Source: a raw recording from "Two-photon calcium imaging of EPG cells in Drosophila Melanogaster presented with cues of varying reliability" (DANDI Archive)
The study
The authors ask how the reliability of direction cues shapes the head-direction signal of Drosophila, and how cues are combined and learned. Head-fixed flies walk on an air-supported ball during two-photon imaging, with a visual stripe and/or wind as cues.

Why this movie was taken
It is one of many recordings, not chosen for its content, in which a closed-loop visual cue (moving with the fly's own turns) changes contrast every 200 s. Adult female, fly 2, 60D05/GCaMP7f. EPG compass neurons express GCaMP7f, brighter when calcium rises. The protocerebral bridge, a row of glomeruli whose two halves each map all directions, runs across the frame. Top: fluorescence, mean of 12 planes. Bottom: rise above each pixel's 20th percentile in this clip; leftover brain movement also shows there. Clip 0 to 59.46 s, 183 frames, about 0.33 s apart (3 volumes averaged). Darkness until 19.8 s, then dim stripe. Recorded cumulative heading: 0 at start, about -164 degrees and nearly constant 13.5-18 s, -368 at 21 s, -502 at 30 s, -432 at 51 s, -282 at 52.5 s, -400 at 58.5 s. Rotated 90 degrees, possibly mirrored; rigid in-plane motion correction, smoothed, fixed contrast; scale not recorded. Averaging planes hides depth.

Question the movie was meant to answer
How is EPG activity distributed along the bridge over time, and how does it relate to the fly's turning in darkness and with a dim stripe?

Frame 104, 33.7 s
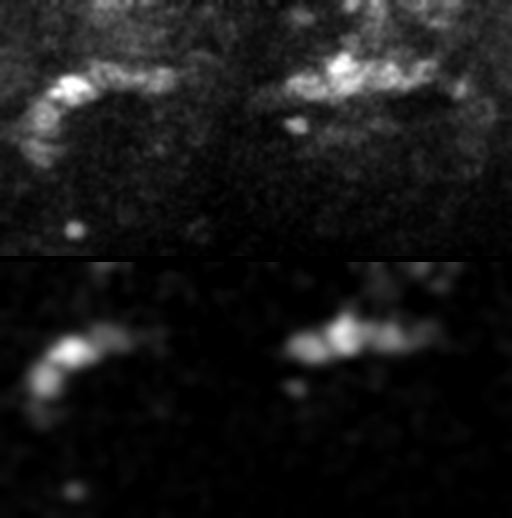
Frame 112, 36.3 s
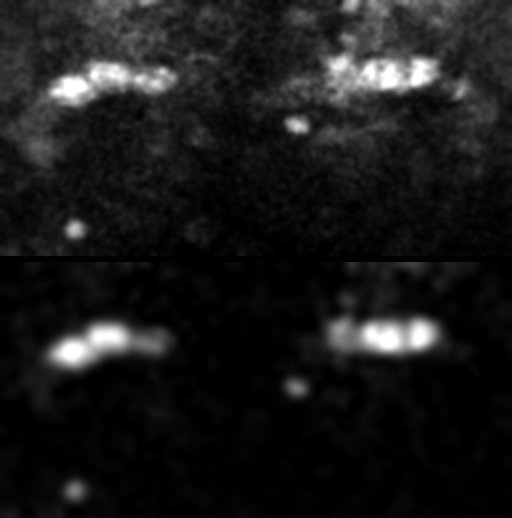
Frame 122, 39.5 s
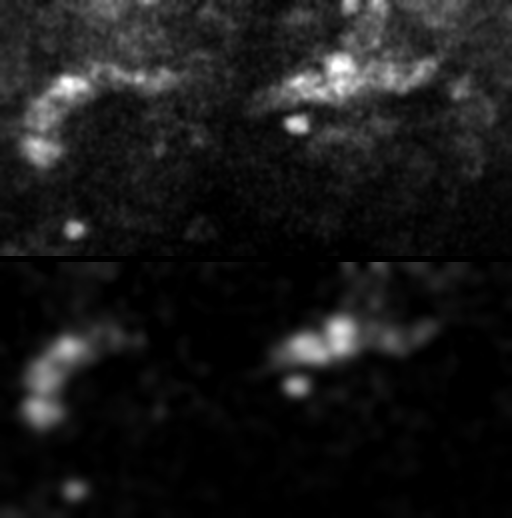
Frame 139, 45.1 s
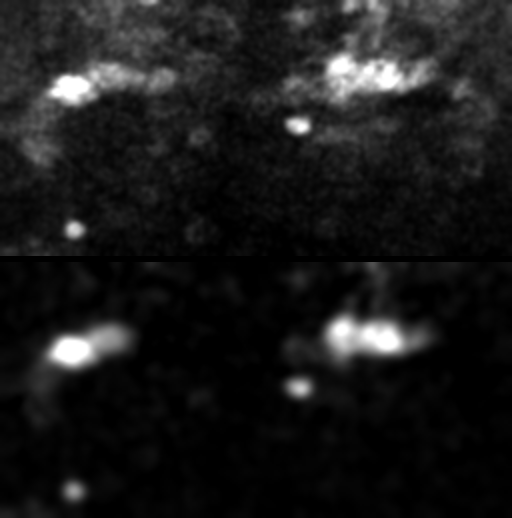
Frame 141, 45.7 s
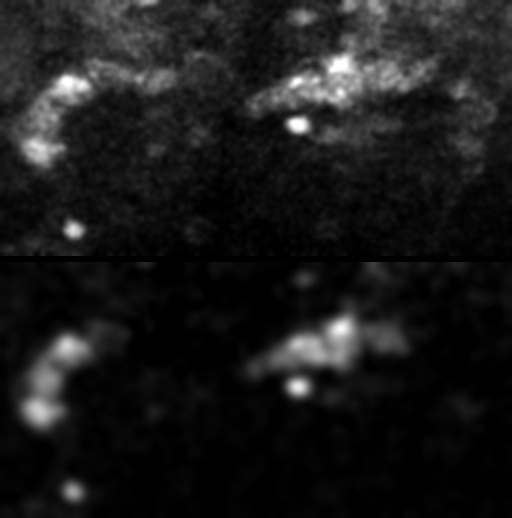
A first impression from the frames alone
Under the dim stripe the bump repeatedly alternates between two neighbouring positions. From 30 to about 49 s the bump goes forward (30-33, 36-39, 41.5, 45.1, 48.4 s) and back (33.7-35.3, 39.5, 43.1, 45.7-47.7, 49.3 s), each swing about half to one and a half glomeruli. Recorded heading stays within roughly -411 to -502 degrees and often moves less than the bump. Some dwells last 2-3 s and transitions take about 0.6 s. This could be scanning turns aliased by 1.5 s heading samples, a gain above one, or a tug between the self-motion estimate and a weak visually preferred position. The last would be interesting for cue uncertainty.

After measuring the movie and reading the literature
Fly compass swings mostly follow its own turns
In one fly walking with a dim stripe, the brain's compass swung back and forth for 20 seconds, and in all 12 clear heading changes on record the compass moved the same way, so the swings are mostly explained by the fly turning, although faster swings between the heading readings could not be checked.

The claim cannot be settled fully here: heading is available only every 1.5 s, and the stripe was never locked or displaced. What follows concerns one 20 s stretch of one fly.

Compass (EPG) neurons carry one bump of activity in each half of the bridge. The first reader saw it go back and forth under a dim stripe, and offered scanning turns missed by coarse heading, high gain, or a tug between self-motion and vision.

The movement is real. Both halves shift together (difference 3.2 degrees sd), two cell bodies follow it, and background motion is a fraction of a pixel. Reversals come every 0.6-2.2 s. Two fixed positions are not established: mode tests change with decoding and window, and 10 of 30 windows across six movies favour two modes too. There is one clear hold, at 30-33 s.

Heading accounts for most of what can be compared. In 12 of 12 heading steps above 8 degrees the bump went the same way; increments correlate at 0.94 with gain 0.95, best at zero lag. Read at the heading times, bump path is 338 degrees and heading 321; read every frame it is 787. The extra path is therefore invisible to the listed heading. Part is probably turning between readings; but while this fly stood still the bump path was already 11 deg/s against 40 in the window, so jitter may supply up to half of the excess.

Several measurements go against a tidy account. The window is among the best in the clip: elsewhere r falls to 0.50 and median gain is 0.63. Three of 30 steps in the clip have the wrong sign, and in 3 of 8 near-still intervals the bump moved 43-54 degrees. Offset wanders 41-63 degrees, and gain is 0.84-1.30 by method. In the five other flies, signs agree in 110 of 133 steps, but in four the sampled bump path exceeds heading by 1.29-2.22 times, and fly 5 decoding largely fails late in darkness.

The source paper says that the bump tracks heading, rests when the fly rests, and is less accurate with weaker cues; its dim cue is barely better than none. Turner-Evans et al. (PMC5440168) show close tracking with drift in darkness. I conclude that real turns, undersampled in the heading list and joined by ordinary drift and jitter, are the most likely explanation (about 80%). That is known behaviour. The tug explanation is untested, at about 3%.

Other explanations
1. Gain above one (about 10%). In-window gain ranges 0.84-1.30 over nine decodings; three z-scored ones have intervals just above 1, the other six include 1. Needs full-rate heading; not run.

2. Extra bump movement without turning: drift or decoding jitter (about 7% as main cause, certainly contributing). For: still-epoch path 11 deg/s, 3 of 8 mismatched still intervals, offset wander. Against as main cause: 12 of 12 signs, r = 0.94.

3. Tug between self-motion and a preferred visual position (about 3%). Predicts two modes and a restoring residual. Mode test is decoding-dependent; residual against displacement r = -0.28 over 13 increments, the sign a restoring pull would give but far too few points. In closed loop stripe and self-motion agree, so this clip cannot separate them; locking or displacing the stripe was not done.

4. In-plane motion, registration, depth averaging (under 1% as sole cause). See cell-body and background checks. Out-of-plane motion was not measured; it would not readily make both halves shift phase together with heading.

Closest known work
PMC12321575 (source; opened by passages): same preparation and cue, bump tracks heading, accuracy lower with weaker cues. Differs: population measures, no analysis of this clip in the passages read.

PMC5440168 (Turner-Evans et al. 2017; opened by passages): E-PG bump matches heading with some drift in darkness, and larger slow shifts are noted; predicts two synchronous bumps in the bridge. Differs: the tracking example is in darkness and in the ellipsoid body, other indicator.

PMC5306390 and PMC10060160: search abstracts only, not opened. Left as new: nothing beyond a described example.

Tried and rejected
Two-mode test: sign depends on decoding and window; 10 of 30 windows elsewhere and here favour two. Slow-run test for dwells: too strict, so not used to reject them. Gain: nine decodings, no firm claim. Restoring force: too few points. Fly 5 after 46.5 s: bump ranges 439 deg while heading is nearly constant; the bump signal is weak there, so probably decoding failure, but a real loss in darkness is not excluded. Literature: no two-position switching of the fly compass found (limited index). Checks did not find the papers sought.

Processing: averaging three volumes blurs swings faster than about 0.3 s and cannot create slow reversals that match heading. Averaging planes hides depth. Excerpting matters: the window was picked because of its swings and is among the best-tracking stretches. Rotation or mirroring fixes only the overall sign, which I set from the whole clip.

